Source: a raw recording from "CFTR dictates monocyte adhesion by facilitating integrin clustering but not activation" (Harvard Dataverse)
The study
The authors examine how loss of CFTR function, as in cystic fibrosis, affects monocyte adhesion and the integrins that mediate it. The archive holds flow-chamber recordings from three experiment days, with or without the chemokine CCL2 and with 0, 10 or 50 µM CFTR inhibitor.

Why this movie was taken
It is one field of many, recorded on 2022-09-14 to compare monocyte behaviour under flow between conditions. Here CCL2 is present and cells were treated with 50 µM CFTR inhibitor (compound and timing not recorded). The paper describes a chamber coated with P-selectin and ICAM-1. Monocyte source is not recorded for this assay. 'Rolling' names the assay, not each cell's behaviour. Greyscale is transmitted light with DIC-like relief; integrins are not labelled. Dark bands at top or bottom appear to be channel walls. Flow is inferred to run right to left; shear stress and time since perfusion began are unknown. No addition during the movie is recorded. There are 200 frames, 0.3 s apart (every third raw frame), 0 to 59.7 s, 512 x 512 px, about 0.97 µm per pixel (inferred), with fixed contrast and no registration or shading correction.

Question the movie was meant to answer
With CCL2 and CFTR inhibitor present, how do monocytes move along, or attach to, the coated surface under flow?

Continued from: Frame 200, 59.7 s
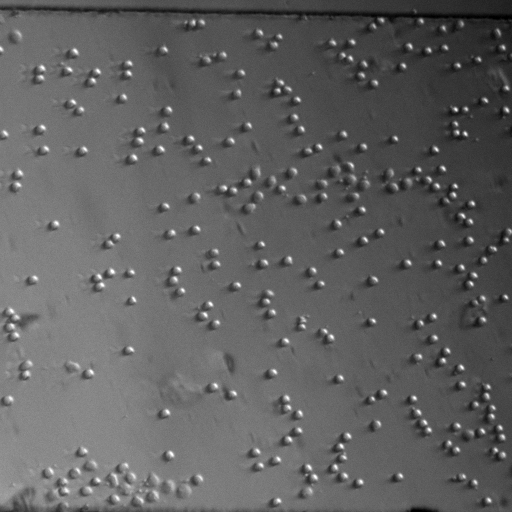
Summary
P-selectin on the floor probably brakes monocytes through short-lived PSGL-1 bonds, while CCL2-activated β2 integrins binding ICAM-1 would stop them. From 0 to 59.7 s most compact monocytes rolled at about 1–6 µm/s, typically near 2.6 µm/s. Supply from upstream raised the number rolling by about a third. Some skipped when their few bonds probably failed together, then were braked again, beside arrested cells (12.3 s) or on open floor (32.7, 36.0 s). One may have been released and recaptured about 140 µm downstream within 0.3 s (36.3–36.6 s), although a separate cell landing would look similar. About 50 attached monocytes, flattened mid-channel and beside the lower wall or still round, were present at 0.0 s, and almost all held throughout. Rollers meeting them often slowed but generally moved on (15.6, 22.2, 51.9 s). One round cell upstream of the mid-channel group held its place for the whole minute, while rollers touched it and passed or were swept away. No roller clearly flattened or stopped for good.

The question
Partly answered. With CCL2 and 50 µM inhibitor, most monocytes roll steadily with occasional skips and releases; about a fifth to a quarter of the cells are firmly attached, flattened or round. The same attached cells are seen from start to end while rollers pass, so attachment preceded the recording and no lasting new arrest was seen in this minute. Contact with attached cells mainly caused temporary braking (12.3–15.6, 49.2–51.9 s). A second field with CCL2 and inhibitor from the same day held a similar number of stationary cells (about 45), whereas one field with inhibitor but no CCL2 and one with neither held only about two to seven. Firm attachment therefore goes with CCL2 even under inhibitor, though these are single fields and perfusion time is unknown. Whether CFTR inhibition reduced arrest cannot be judged without a CCL2-only field, an integrin readout and known shear. One minute is also short for spreading.

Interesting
1. Arrest and flattening may be separable. A round cell held its place upstream of the mid-channel group from 0 to 59.7 s while rollers passed. Integrins might bind without the cytoskeletal step that spreads the cell. Confident of the holding, unsure of the cause. Test: longer recordings with β2-integrin blockade, an activation-reporting antibody and an actin label.

2. A small cell towed a clump of small bodies from 0 s, and the clump flipped from its upstream or flank side to its downstream side in 0.3–0.6 s (about 6, 31, 42.5 and 52.4 s) while the cell advanced only about 0.5–3 µm. That is too little for a half turn by rolling, so flow probably threw the clump forward, as it does broken rear tethers of other leukocytes [PMC4928115]; it is not good evidence that the cell rotates. The bodies could be platelets or cell fragments; their identity is a guess. Test: CD41 and annexin V labelling, a membrane label and faster imaging.

3. Flattened cells are clustered, yet lasting capture by them was not evident. Patchy coating or local flow may explain the clusters better than cell-to-cell recruitment, though earlier recruitment remains possible. Low confidence. Test: image labelled P-selectin and ICAM-1, map flow with beads, record from first perfusion, and block L-selectin.

